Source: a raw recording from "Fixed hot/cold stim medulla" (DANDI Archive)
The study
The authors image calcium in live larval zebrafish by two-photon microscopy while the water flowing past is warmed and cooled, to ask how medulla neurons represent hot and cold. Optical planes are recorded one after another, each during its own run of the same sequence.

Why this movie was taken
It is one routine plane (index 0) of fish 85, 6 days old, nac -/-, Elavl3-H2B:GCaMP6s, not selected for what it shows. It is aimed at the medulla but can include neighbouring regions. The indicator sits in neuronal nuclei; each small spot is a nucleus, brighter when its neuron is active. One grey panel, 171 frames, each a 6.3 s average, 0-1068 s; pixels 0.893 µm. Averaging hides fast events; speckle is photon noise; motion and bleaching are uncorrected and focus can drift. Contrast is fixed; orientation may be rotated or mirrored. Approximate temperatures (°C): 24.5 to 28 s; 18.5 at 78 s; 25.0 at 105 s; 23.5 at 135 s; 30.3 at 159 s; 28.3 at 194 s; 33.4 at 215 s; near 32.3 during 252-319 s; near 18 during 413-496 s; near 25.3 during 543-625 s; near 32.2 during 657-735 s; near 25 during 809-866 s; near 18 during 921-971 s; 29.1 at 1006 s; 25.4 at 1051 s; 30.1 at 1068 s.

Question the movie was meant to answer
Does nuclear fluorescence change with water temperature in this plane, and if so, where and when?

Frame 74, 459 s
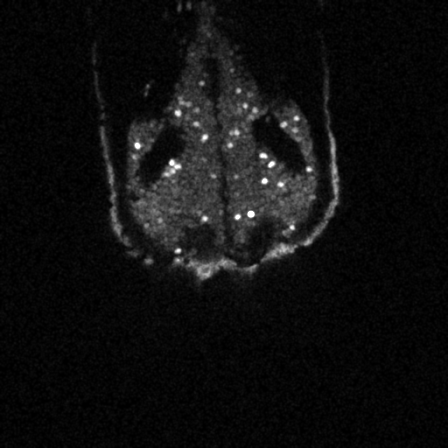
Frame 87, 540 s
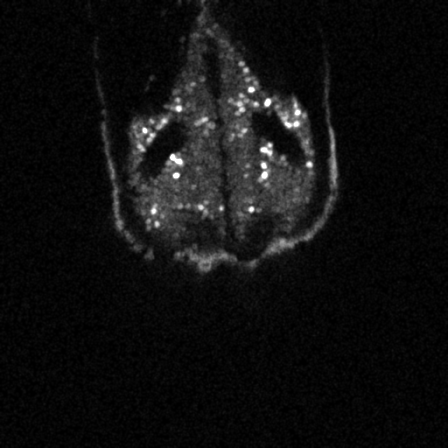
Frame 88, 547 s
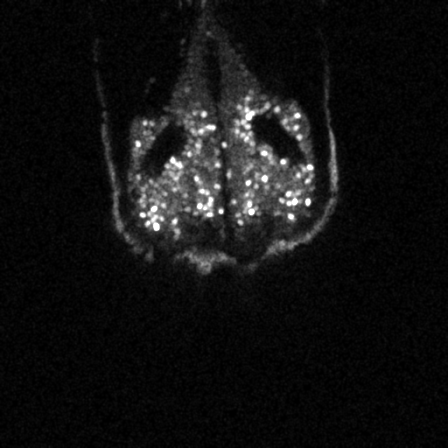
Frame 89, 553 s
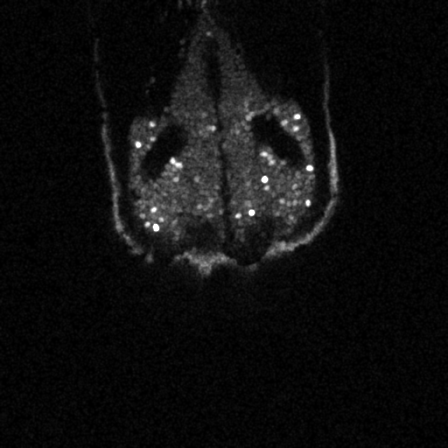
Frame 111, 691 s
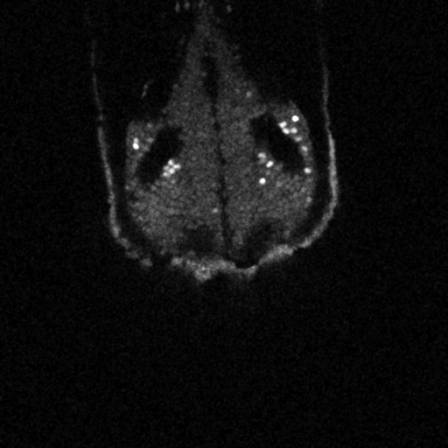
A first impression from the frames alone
One-frame synchronous bilateral burst of dozens of neurons after rewarming, with near-complete collapse. At 547 s the blunt half becomes far more crowded than in any other displayed frame, while the taper that was bright at 540 s goes dim. By 553 s most of these nuclei are near background, although landmarks are nearly still. The set differs from the cold set and from the movement-linked taper pattern. It directly follows the quietest displayed moment (515 s) and a tissue jump (540 s). It could be post-struggle arousal, rebound from cold-related inhibition, or a brief hypersynchronous event. The fall is fast for nuclear GCaMP6s, so firing may have been short and early in the frame, or a depth change may contribute. My earlier summary reports a comparable burst in another plane at a different time and steady 25 °C, which weakens rewarming as a fixed trigger.

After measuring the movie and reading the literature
Rare hindbrain-wide burst, three of four planes
In one larval zebrafish, dozens of brain cells lit up together for about six seconds, once per run, in three of four imaged planes, each time within a minute of the water returning to 25 °C after a long cold spell, but never in two other fish; the cause is untested.

What caused this burst could not be tested: there is no tail recording, no unaveraged frames and no reference stack. What is seen is one fish, 3 of 4 planes.

The burst itself is real. In plane 0 the hindbrain is quiet as water rewarms from 18 °C (521-534 s), apart from a left lateral cluster. At 540 s the tissue shifts and movement-linked cells light up. In the next 6.3 s bin the blunt half fills with bright nuclei on both sides; two bins later most are dark. Of 146 spots, 48 exceed half their burst brightness at no other time, while no other frame has more than 8. They need not be silent otherwise, since the threshold scales with burst brightness; other thresholds were not tried. Some of the 146 are skin, and 45 are also active in the cold.

Could processing have made it? Fifteen raw frames are averaged, so 'synchronous' means within 6.3 s, and a quick depth change could be hidden. Averaging cannot create dozens of bright nuclei. There are no repeated frames, off-brain and skin levels are flat, and the static structure best matches dim frame 89. The decay is ordinary.

The same scan finds one event in plane 6 (597 s; 91 of 247 spots) and one in plane 8 (591 s; 53 of 174), none in plane 9 and none in two other fish, where no frame exceeds 14 (views 12-16). Each follows the long cold hold: 3 of 4 such exits in this fish, 0 of its 8 other cold exits, 0 of 6 in the other fish. Random timing gives p=0.006 for so tight a cluster, but I chose the window afterwards and the delay after reaching 25 °C varies from about 4 to 56 s. A temperature trigger is suggestive only.

I favour, at about even odds, a rare struggle or arousal event. In plane 0 the burst follows a shift and the movement-linked cells; in plane 6 it ends with the joint-largest shift. Against this, eight other sizeable shifts in plane 0 gave at most 4 burst-only spots, and in plane 8 the tissue hardly moved and the main movement set joined little above its usual level (33% against 23%). A hypersynchronous network event or an unlogged stimulus remains possible.

The record does not mention it and I found no source paper. The nearest paper opened describes a calcium surge during anaesthetic cooling (PMC8996001), likened to slow spreading depolarisation. What is left as new is a fast, isolated burst after rewarming, in one fish; if it is a struggle, it would be unsurprising.

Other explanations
1. Brief hypersynchronous network event not secondary to movement (about 20%). For: mass recruitment, abrupt onset, quick return, little movement in plane 8. Against: single and isolated; only 17-38% of cold-set cells join; no electrical recording. Plane 6 starts weakly one frame early (0.23).
2. Unrecorded stimulus such as a bubble, pump click or vibration (about 18%). For: planes 6 and 8 are 6 s apart. Against: plane 0 is about 45-50 s earlier, plane 9 has nothing, and the record lists none.
3. Direct thermal response: rebound from cold or 25 °C tuning (about 7%). For: always after the long cold hold. Against: delay after reaching about 25 °C is 4, 56 and 52 s; nothing at other passages through 25 °C; absent in plane 9 and both other fish.
4. Brief visit to another depth within the bin (about 4%). Against: structural match and constant skin, small shift in plane 8. It may still add a few cells.
5. Spreading depolarisation (<1%): slow, whereas this is bilateral in one bin and gone in about 12 s.

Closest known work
Nearest opened: PMC8996001. Gradual cooling of larvae induces a widespread calcium surge in pretectum and hindbrain. Same: temperature and widespread hindbrain calcium. Differs: it occurs during anaesthetic cooling, is likened to slow spreading depolarisation and attributed to energy failure; ours follows rewarming from 18 °C and clears in about 12 s. Left as new: an isolated, fast, once-per-run burst of otherwise little-used cells early in the 25 °C hold, in one fish.
PMC6424556 (passages): PTZ gives large brain-wide synchronous transients one to two times per minute; drug-induced and repeated.
PMC8184515 (passages): stxbp1b mutants show tectal cascades, rarely seen in wild type; different genotype and region.
PMC6134141 (passages): hindbrain maps during swimming; obvious struggles excluded.
PMC7618495 (passages): broad reticulospinal recruitment for most swim types; escapes poorly represented. It makes broad recruitment in a motor event unsurprising.
PMC12393609 (passages): vigorous tail swinging at two-photon imaging onset described as common; catecholamine-deficient larvae.

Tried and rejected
Depth visit: static-structure correlation, masking and matched-shift frames; not supported as main cause, not excluded.
Light or gain flash: off-brain and skin levels flat.
Duplicate frames: none in any movie.
Abnormally fast decay: rejected.
Ordinary movement response: frames 13, 27, 35, 99, 104 hold 0-8 burst-only spots against 48.
Blur as a jolt index: uninformative, z=1.3 at frame 87, 0.1 at 88.
Direction of spread: early fraction against y about 0; late residual 0.46, 0.32, 0.11 in planes 0, 6, 8; too coarse to claim spread.
Not run: unaveraged 2.4 Hz frames, tail recording, other planes (not available). Threshold sensitivity of the burst-only count was not tested. The same cells were not matched between planes.

